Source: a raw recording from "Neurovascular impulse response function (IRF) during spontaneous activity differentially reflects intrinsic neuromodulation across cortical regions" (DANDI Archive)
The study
The authors use widefield imaging of the dorsal cortex in awake, head-fixed mice to relate spontaneous neuronal activity, haemoglobin changes and release of norepinephrine or acetylcholine, while pupil, whisking and body movement track arousal.

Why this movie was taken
It is one of many resting-state recordings, not chosen for what it shows; no stimulus was given. Female Thy1-jRGECO1a mouse with EEG electrodes, imaged through cranial windows over both hemispheres, anterior up. Left: population neuronal calcium (jRGECO1a). Middle: norepinephrine (GRAB-NE). Right: total haemoglobin (blood volume, from reflectance). All panels show the same field as change from each pixel's clip median: brighter is more, darker is less. Outside the exposed cortex is black. Single cells are not resolved. The clip is a 54 s excerpt, 181 frames, about 0.3 s apart; in the middle and right panels every second frame is interpolated. Images are smoothed; fluorescence was corrected for haemoglobin absorption, but vessel artefacts can remain. Motion and bleaching were not corrected for this clip. Spatial scale not recorded. Measured separately: pupil 14-18% of eye diameter until about 34 s, then widening to 38% by the end (recording median 37); whisking and body movement low, slightly higher in the last 4 s.

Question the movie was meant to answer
How do spontaneous neuronal calcium, norepinephrine and blood volume vary together over the cortex, and does their relation depend on arousal?

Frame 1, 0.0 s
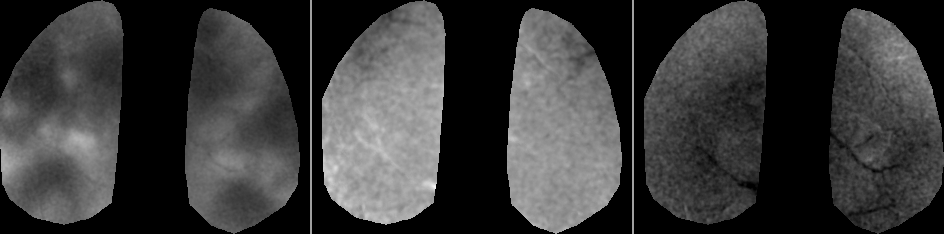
The dorsal cortex of an awake mouse couples three systems here. Excitatory neurons, mostly pyramidal cells expressing jRGECO1a under Thy1, raise calcium when they fire. Locus coeruleus axons branch throughout the cortex and release norepinephrine, which GRAB-NE reports outside the cells. Pial and penetrating vessels set local blood volume. From other work, active neurons and astrocytes dilate arterioles with a lag of about a second; norepinephrine contracts arteriolar smooth muscle, although locus coeruleus activation has been reported both to lower and to raise cortical flow (PMC12516802). It also shifts cortex toward a desynchronised state. With no stimulus, the recording asks how these signals covary and whether arousal changes their relation.

The pupil record puts the mouse at low arousal, perhaps drowsy, though without the EEG I cannot call sleep. Neuronal calcium is patchy: posterior-medial territories are active while anterior-lateral and far-posterior ones are quieter, roughly mirrored across hemispheres, as expected from callosal and shared thalamic input. Norepinephrine is much more even, fitting diffuse release, and sits close to its median for the clip, slightly above it on the left and below it on the right. Blood volume is a little low, especially along large surface vessels reaching the midline, probably veins or narrowed arteries, and higher in right anterolateral cortex. One frame cannot reveal coupling or lag.

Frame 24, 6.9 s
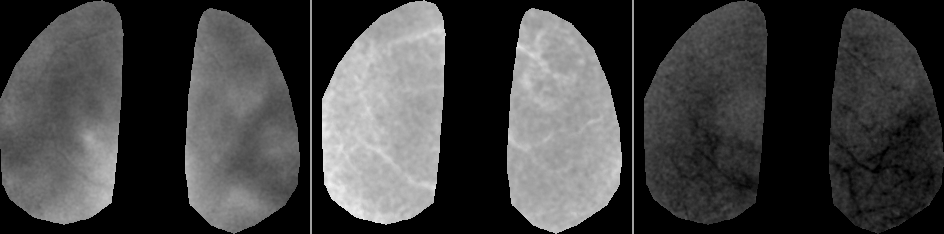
Cortical neurons are firing in large, brief synchronous events, probably the slow-wave-like activity expected when arousal is low, and the first of them is followed by arterial dilation. At 0.3-0.6 s lateral and posterior populations fire intensely in both hemispheres, most strongly on the left. Blood volume then climbs by about 2 uM across posterior cortex, along branching arteries and between them, to a peak at 1.2 s. The lag of under a second to a second fits neurovascular coupling.

A second lateral burst, probably in somatosensory cortex, comes at 3.6 s, and by 4.5 s the left territory is the quietest in view, suggesting a collective silent phase. Anterior-lateral neurons fire at about 5 s, and with lateral ones again at 6.3 s, before activity flattens by 6.9 s. Blood volume has drained by 3.6 s, partly recovers near 5 s, mainly in central cortex, and is low again by 6.6 s. The left lateral rise after 3.6 s is small, so coupling is uneven.

Norepinephrine varies oppositely: it dips at 1.2 s and again near 5 s, then rises to about 1-2% above its median by 6-7 s while the pupil stays small, so bleaching cannot explain its level. This fits adrenergic vasoconstriction, but the vessels appear with inverted contrast in the two signals, so residual haemoglobin absorption probably contributes.

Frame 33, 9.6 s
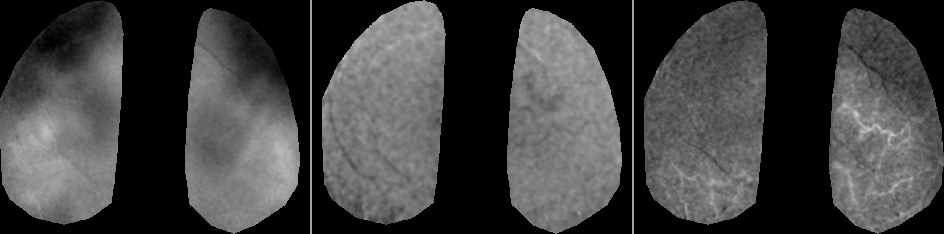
Cortical neurons pass through another cycle of silence and synchronous firing, and the arteries again respond. At 7.2 s much of central cortex is quiet while anterior-lateral territories start to fire. By 7.8 s these and posterior-lateral patches, probably somatosensory, are active in both hemispheres. Activity occupies central and posterior cortex at 8.4 s, and the anterior-lateral areas fall silent by 8.7 s, probably a down state. Medial patches follow at 9.0 s, then posterior-lateral ones again. The changing pattern suggests linked regional up and down states rather than one travelling wave.

Blood volume rises from about 8.7 s along branching vessels in right central and both posterior cortices, presumably dilating pial arteries; the straighter vessels staying low are probably veins. The roughly one-second lag fits neurovascular coupling, but anterior cortex, which also burst, lacks a comparable response.

Norepinephrine falls broadly after 8.4 s, by about 2.5% within two seconds and between vessels as well as along them, so waning vasoconstriction could contribute. The fall accompanies the rise in blood volume rather than clearly leading it, so residual haemoglobin absorption remains an alternative.

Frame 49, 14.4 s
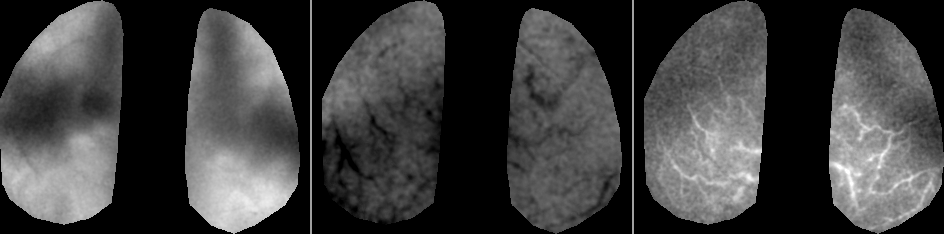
Cortical networks keep cycling through regional bursts and silences, and posterior arteries now dilate most strongly so far. Lateral, probably somatosensory, neurons fire intensely in both hemispheres around 10.5 s, and posterior-medial foci follow at about 12 s. At 12.6 s nearly all anterior and central cortex falls silent together. Posterior populations then fire at 13.2 s and again at 13.8 s, the strongest firing there so far, with an anterior-lateral and polar burst between them while the lateral territory is silent. This alternation of near-global silence and intense firing fits slow-wave-like states at low arousal.

The earlier arterial dilation subsides by about 11.4 s in medial cortex, leaving right lateral cortex relatively blood-rich about a second after its burst; the left lateral burst draws only a weaker rise. Posterior-medial arteries refill from 12.6 s, within a second of the medial foci, and keep filling through 14.4 s after the two posterior bursts. Both sequences support local neurovascular coupling.

Norepinephrine has been sliding since the last interval and is about 1% below its median by 11.4-12.6 s, before the posterior refilling becomes strong. It drops further, to about -2.5%, by 14.4 s, most in left posterior cortex. Waning adrenergic tone could therefore help the dilation, although dark vessels in its signal again implicate residual haemoglobin absorption.

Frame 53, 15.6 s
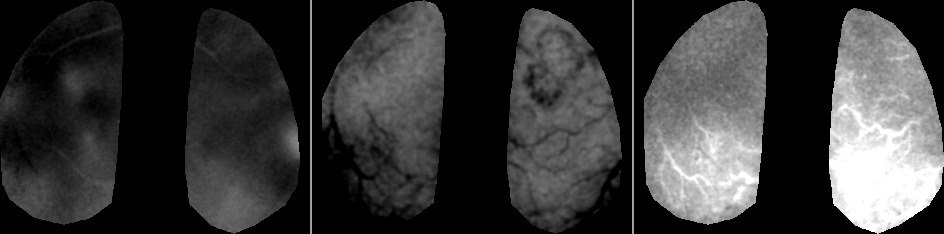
Cortical networks go through a rapid off-on-off sequence, consistent with delta-range slow activity at low arousal. Neurons quiet broadly at 14.7 s, then posterior cortex fires in both hemispheres at 15.0 s, more strongly on the right, with left lateral cortex joining. By 15.6 s most of the cortex is quiet, probably a down state, except for a right lateral focus. Sampling every 0.3 s could miss faster cycles.

Posterior arteries keep dilating, and from 15.3 s blood fills the tissue between them in right posterior cortex, suggesting recruitment of smaller vessels. Blood volume there reaches about 4 uM above its median, at the top of the displayed range. Filling was under way before the 15.0 s burst, so it probably sums responses to the preceding posterior bursts and this one. The left hemisphere responds less, despite substantial firing.

Norepinephrine is at its lowest so far, about 3% below its median and more than 4% below its level at 8.4 s, as blood volume is at its highest. Low adrenergic tone may therefore let these bursts produce unusually large dilations. The match is not local, however: norepinephrine is lowest in left posterior cortex, where filling is weaker, so neither waning norepinephrine nor simple absorption by the added blood sets the pattern between hemispheres.

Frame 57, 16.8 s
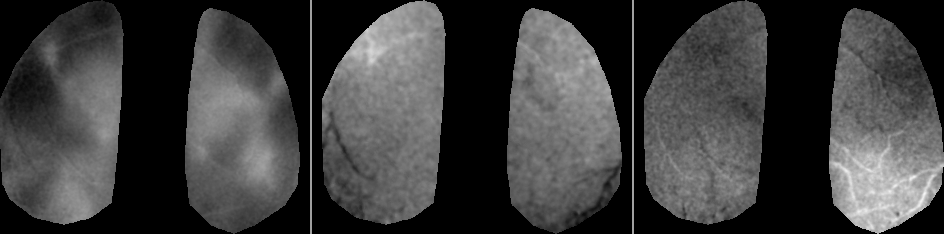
Cortical neurons swing out of the down state into an intense but local burst, while the posterior vessels give back the blood they had gained. At 15.9 s left lateral cortex fires hardest, with weaker firing at the right lateral edge and in anterior-medial cortex on both sides. Activity shifts into central and posterior cortex by 16.5 s, and left lateral cortex is silent by 16.8 s, so each region again enters its down state at its own time.

In right posterior cortex, the tissue blood-volume rise fades first, leaving the larger arteries outlined, as expected when a summed response to earlier bursts ends. No left lateral rise has followed the burst after 0.9 s, though this may be too early.

Norepinephrine rises broadly from 16.2 s, most in left anterior-lateral cortex. Blood was already falling by 15.9 s, so norepinephrine probably did not start the decline, but could reinforce it by vasoconstriction. The anterior vessel brightening there suggests some residual haemoglobin absorption. The pupil remains small, so this is no evident arousal.

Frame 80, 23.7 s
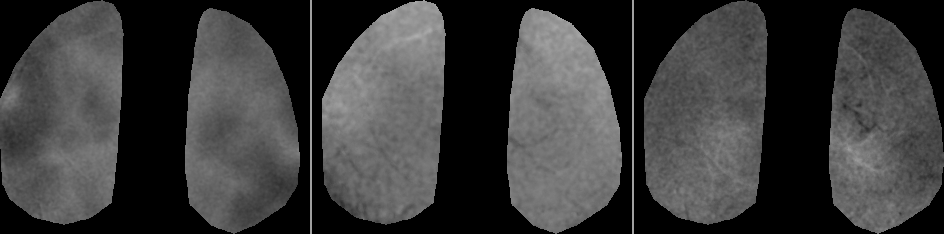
Cortical networks complete a strong bout of regional bursting, then fall into relative quiet, and arteries dilate where the last large burst occurred. Lateral, probably somatosensory, cortex and anterior-medial cortex fire intensely in both hemispheres at about 18 s while a left medial territory is silent. At 18.9 s the whole posterior half of both hemispheres fires in one of the strongest events so far, with anterior cortex silent. Paired posterior-medial populations dominate again by 20.4 s. At 21.3 s left anterior-lateral neurons fall deeply silent as medial foci persist, and by 22.5 s firing is weak nearly everywhere.

The 18.9 s burst adds only about 0.3 uM to blood volume, which was already raised. After the 20.1-20.7 s firing, by contrast, central and posterior-medial arteries fill, most on the right, to a peak in both hemispheres at about 21.6 s, roughly a second later. Response size therefore does not simply follow burst size. By 23.7 s some right branches fall below baseline, suggesting reconstriction or an undershoot. Left lateral blood volume does rise after the 17.7 s burst, but modestly.

Norepinephrine stays 1-2% below its median through most of this bout, dips further during the 21-22 s dilation and begins to recover only as blood drains. This could assist reconstriction, but dark vessels in its signal keep residual haemoglobin absorption plausible. The pupil remains small.

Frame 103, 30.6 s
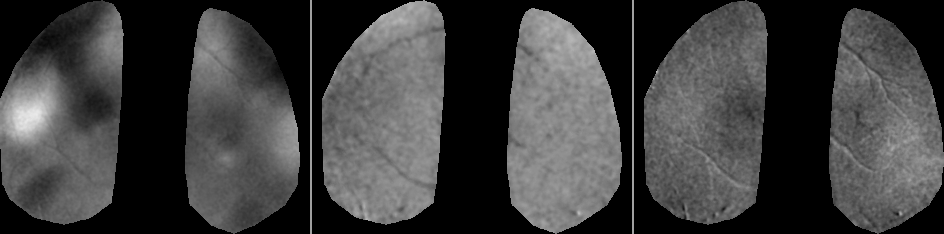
Lateral and anterior cortical networks burst in turn, and anterior vessels respond clearly. At 24.6 s lateral foci fire in both hemispheres, most intensely on the left; at 24.9 s anterior-lateral neurons take over while medial and posterior populations are deeply silent, and right central arteries fall further below baseline. By 25.2-25.8 s branching right anterior-lateral arteries fill, within about a second of the burst, so anterior cortex shows neurovascular coupling, although the left responds about half as strongly. Left lateral cortex fires intensely again at 26.4 s, with a right counterpart and little added blood on either side. Firing moves into posterior territories by 27.0 s and medial ones by 28.2 s, with blood volume there peaking near 27.6 s and draining by 29.4 s. Lateral cortex then fires from 29.4 s, most intensely on the left at 30.6 s while anterior-lateral cortex is silent.

Norepinephrine falls at 25.8-26.4 s, most in anterior-lateral cortex on both sides, then mainly posteriorly at 27.6-28.2 s, and recovers as blood drains. These regional dips coincide with the regional blood rises, and sharp dark anterior vessels make residual haemoglobin absorption a strong contributor, though reduced release could add. Paired light-dark vessel edges at 30.6 s probably reflect slight brain movement, not dilation. The pupil remains small.

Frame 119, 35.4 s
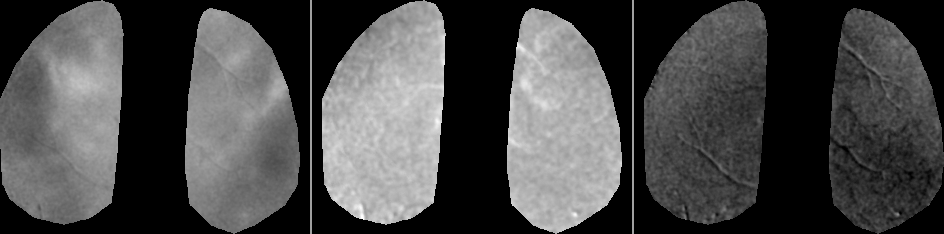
The mouse appears to be leaving its low-arousal state: norepinephrine, which has climbed irregularly since its low near 16 s, rises above its median across both hemispheres as blood leaves the cortex, and the pupil starts widening at about 34 s. Regional bursting continues first. Medial and posterior cortex fire together in both hemispheres at 31.8 s, and right anterior-lateral arteries fill by 32.4 s, after anterior-lateral firing about a second earlier. Left lateral neurons fire intensely at 33.0 s, with a weaker right counterpart, then fall silent as anterior-lateral cortex fires at 33.9 s. By 34.5 s posterior cortex is quiet too, but at 35.1 s activity returns broadly, and at 35.4 s it is strongest in left central-medial cortex. Whole-cortex swings are already smaller after the 31.8 s burst, which could be the start of desynchronisation.

Norepinephrine lifts slightly by 33.6 s and strongly by 35.4 s, between vessels as well as along them, probably from increased locus coeruleus firing. Blood volume falls from 33.0 s to its lowest since about 7 s, without a clear rise after the left lateral burst, consistent with adrenergic vasoconstriction overriding local coupling. Bright vessels in the norepinephrine signal mean falling haemoglobin absorption may inflate its rise; paired vessel edges suggest brain movement.

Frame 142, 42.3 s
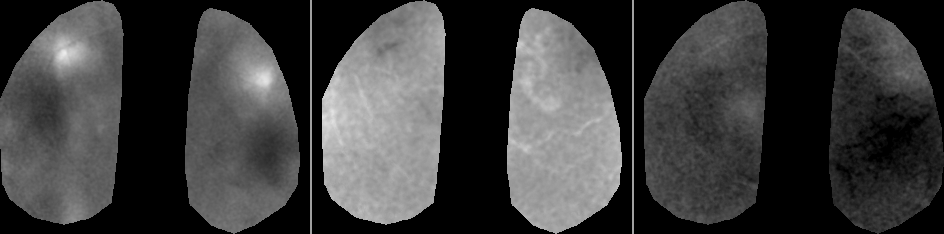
Norepinephrine and blood volume settle into an opposed state as the pupil widens, and neuronal bursts become fewer and weaker, though not absent. The shift at 35.4 s did not hold: by 36.0 s norepinephrine has dropped and blood has returned along vessels and between them. Both reverse by 37.8 s. Norepinephrine then stays about 0.5-1.5% above its median and blood stays low, deepest in right posterior-lateral cortex, probably through adrenergic constriction. Norepinephrine is highest in left lateral cortex at about 40 s, not where blood is lowest, so haemoglobin absorption alone does not explain its pattern, although bright vessels show that it contributes.

The swings of calcium averaged over the cortex are now about half their size in the first 30 s, consistent with partial desynchronisation. Local bursts persist: left lateral cortex fires intensely at 37.5 s, posterior neurons fall silent at 39.0 s, and paired anterior-lateral populations fire at 40.5, 41.1 and 42.3 s beside quiet lateral cortex. Left medial firing at 40.2-40.8 s precedes a faint blood rise there at 42.0 s, and right anterior-lateral blood volume also lifts near its focus. Local coupling therefore seems to survive on a lowered baseline. Lateral silence may add to the right-sided deficit.

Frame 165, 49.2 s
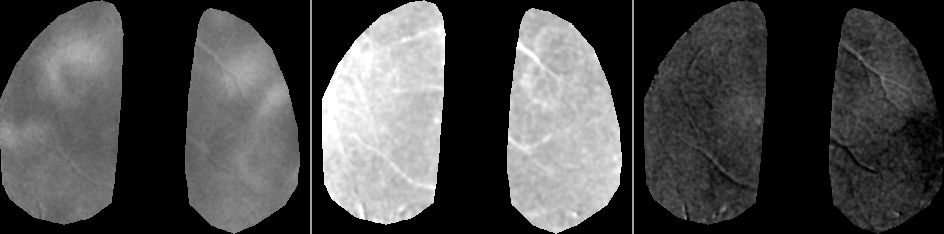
Norepinephrine climbs to its highest level so far as the pupil keeps widening, blood leaves the cortex again, and neuronal bursts stay regional before weakening. Anterior-lateral populations fire at 43.5 s, then lateral ones intensely in both hemispheres at 44.1-44.7 s. The left lateral population is silent by 45.6 s, and anterior-lateral cortex fires strongly on both sides at 45.9-46.5 s beside quiet lateral cortex. Only from about 46.8 to 49.2 s is activity low in contrast, in keeping with a partly desynchronised state between bursts.

Local neurovascular coupling persists: right anterior-lateral blood volume rises by about 43.5 s, after the 42.3 s burst; right posterior-lateral cortex refills by 45.0-45.6 s, about a second after the lateral one; and right anterior and central arteries dilate strongly, by up to 1.7 uM at 48.0 s, one and a half to two seconds after the anterior-lateral burst. The same burst on the left yields only about 0.4 uM.

Norepinephrine begins rising in left lateral cortex at 46.8 s, falls back at 48.0 s as the arteries fill, and is about 2-3% above its median everywhere by 49.2 s, when those arteries have narrowed, consistent with adrenergic constriction. The vessels' opposite contrast at 48.0 s implicates haemoglobin absorption, but blood is lowest in right lateral cortex, away from the left-sided norepinephrine peak. Paired vessel edges suggest brain movement.

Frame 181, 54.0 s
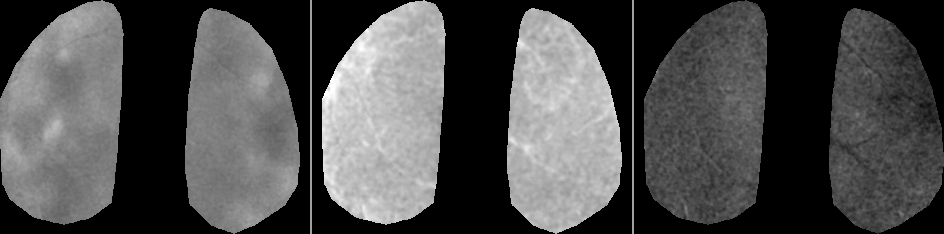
Arousal keeps rising, and norepinephrine reaches its highest level of the recording excerpt at about 50.4 s, roughly 2.7% above its median. Cortical neurons still fire in regional bursts, but these stay small beside those at low arousal, so partial desynchronisation holds. Left lateral and central populations fire at 49.8-50.1 s, along with right central and lateral cortex, while anterior-lateral cortex is quiet. Activity evens out by 51.6 s, then left lateral and central territories fire, and at 53.1 s much of both hemispheres fires together, strongest in right anterior-medial cortex. By 54.0 s only compact foci stand out, strongest in left lateral cortex; with whisking and movement slightly higher, these could be small somatosensory representations, but that is a guess.

Blood refills central and posterior cortex by 51.0 s, about a second after the burst, as norepinephrine eases. Both reverse by 52.2 s, when right lateral cortex is about 1.6 uM below its median, and blood partly returns by 54.0 s, about a second after the 53.1 s burst. Coupling thus seems to persist on a low, probably adrenergically constricted baseline, although opposite vessel contrast keeps haemoglobin absorption plausible. The fixed anterior rings in the norepinephrine signal are probably optical or uneven sensor expression, not local release. One arousal transition cannot establish dependence.

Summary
Pyramidal neurons fire in regional bursts, arterioles dilate in response, and norepinephrine from locus coeruleus axons probably constricts vessels and shifts cortical state. Up to about 34 s, with a small pupil, lateral, anterior-lateral and posterior populations burst and fall silent, often at different times, closely mirrored across hemispheres and sometimes nearly all together (silence at 12.6 s, posterior bursts at 13.8, 15.0 and 18.9 s), resembling slow-wave activity. Blood volume rises about a second after nearby bursts: in posterior cortex at 1.2 s and most strongly near 15.6 s, in central arteries at 21.6 s and in right anterior-lateral arteries at 25.8 s. Norepinephrine is raised at 6-8 s, falls to its lowest near 16 s and then climbs irregularly.

From about 34 s the pupil widens. Norepinephrine crosses its median, dips briefly at 36.0 s, then stays mostly raised, highest near 50 s, with blood volume mostly low. Calcium swings averaged over the cortex fall to about half. Large posterior bursts become rare, while anterior-lateral and left lateral bursts persist nearly as strong, and blood rises still follow bursts, as at 48.0 and 51.0 s. The pupil reaches only about its recording median, so this is a return from low arousal to ordinary wakefulness, not high arousal.

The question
Partly. Local blood volume follows local calcium by about 0.9-1.5 s (mean correlation near 0.4, well above time-shifted data), though response size varies between bursts. Over the cortex, blood volume and norepinephrine vary inversely (r about -0.8), most tightly in their slow drift. Calcium is regional, whereas norepinephrine changes are mainly shared by the whole cortex.

Arousal goes with lower blood volume, higher norepinephrine and weaker, less widespread bursts. In other head-fixed mice blood volume is likewise higher in NREM sleep than in waking (PMC7758068), and slow widefield calcium fluctuations are larger when the pupil is small (PMC7758730). The local calcium-to-blood response, however, has a similar lag and size per burst before and after 34 s, so coupling seems to survive on a lower baseline. The opposed pattern is not tied to pupil alone: it also appears at 6-8 s with a small pupil. Norepinephrine does not lead blood volume at the 0.6 s sampling, so constriction is not shown, and opposite vessel contrast means residual haemoglobin absorption may exaggerate the relation. A norepinephrine-insensitive sensor in another mouse shows only a weak inverse relation (r about -0.2), which favours a real signal. There is only one transition.

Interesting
1. Norepinephrine falls by more than 4% from about 8 to 16 s and recovers over some 20 s while the pupil stays small. This may be part of a slow locus coeruleus cycle like that of mouse NREM sleep, whose rising phase often brings microarousals (PMC13524380). Confidence is low: one cycle, and haemoglobin may contribute. Test with EEG staging and locus coeruleus recordings.

2. Territories burst independently of their neighbours more than of their mirror partners: anterior-lateral and lateral cortex of one hemisphere correlate only weakly (about 0.3-0.5, then 0.1-0.2 after 34 s), matching areas of the two hemispheres at about 0.8. Anterior-lateral cortex fires beside quiet lateral cortex at 42.3 and 46.2 s, and the reverse holds at 44.7 s. The pattern is clear; its cause, thalamic drive or inhibition between areas, is a guess. Test with atlas registration and silencing of one territory.

3. Left lateral cortex bursts as strongly as the right, but blood volume then rises only about 0.3 uM, against 0.9 uM on the right, and the anterior-lateral areas differ in the same direction. Vascular reactivity, vasodilating interneuron activity or local constriction may differ between sides, or the windows may. Confidence is moderate in the asymmetry here, low in a biological cause. Test across sessions and mice with matched whisker stimulation, a carbon dioxide challenge and local adrenergic blockade.

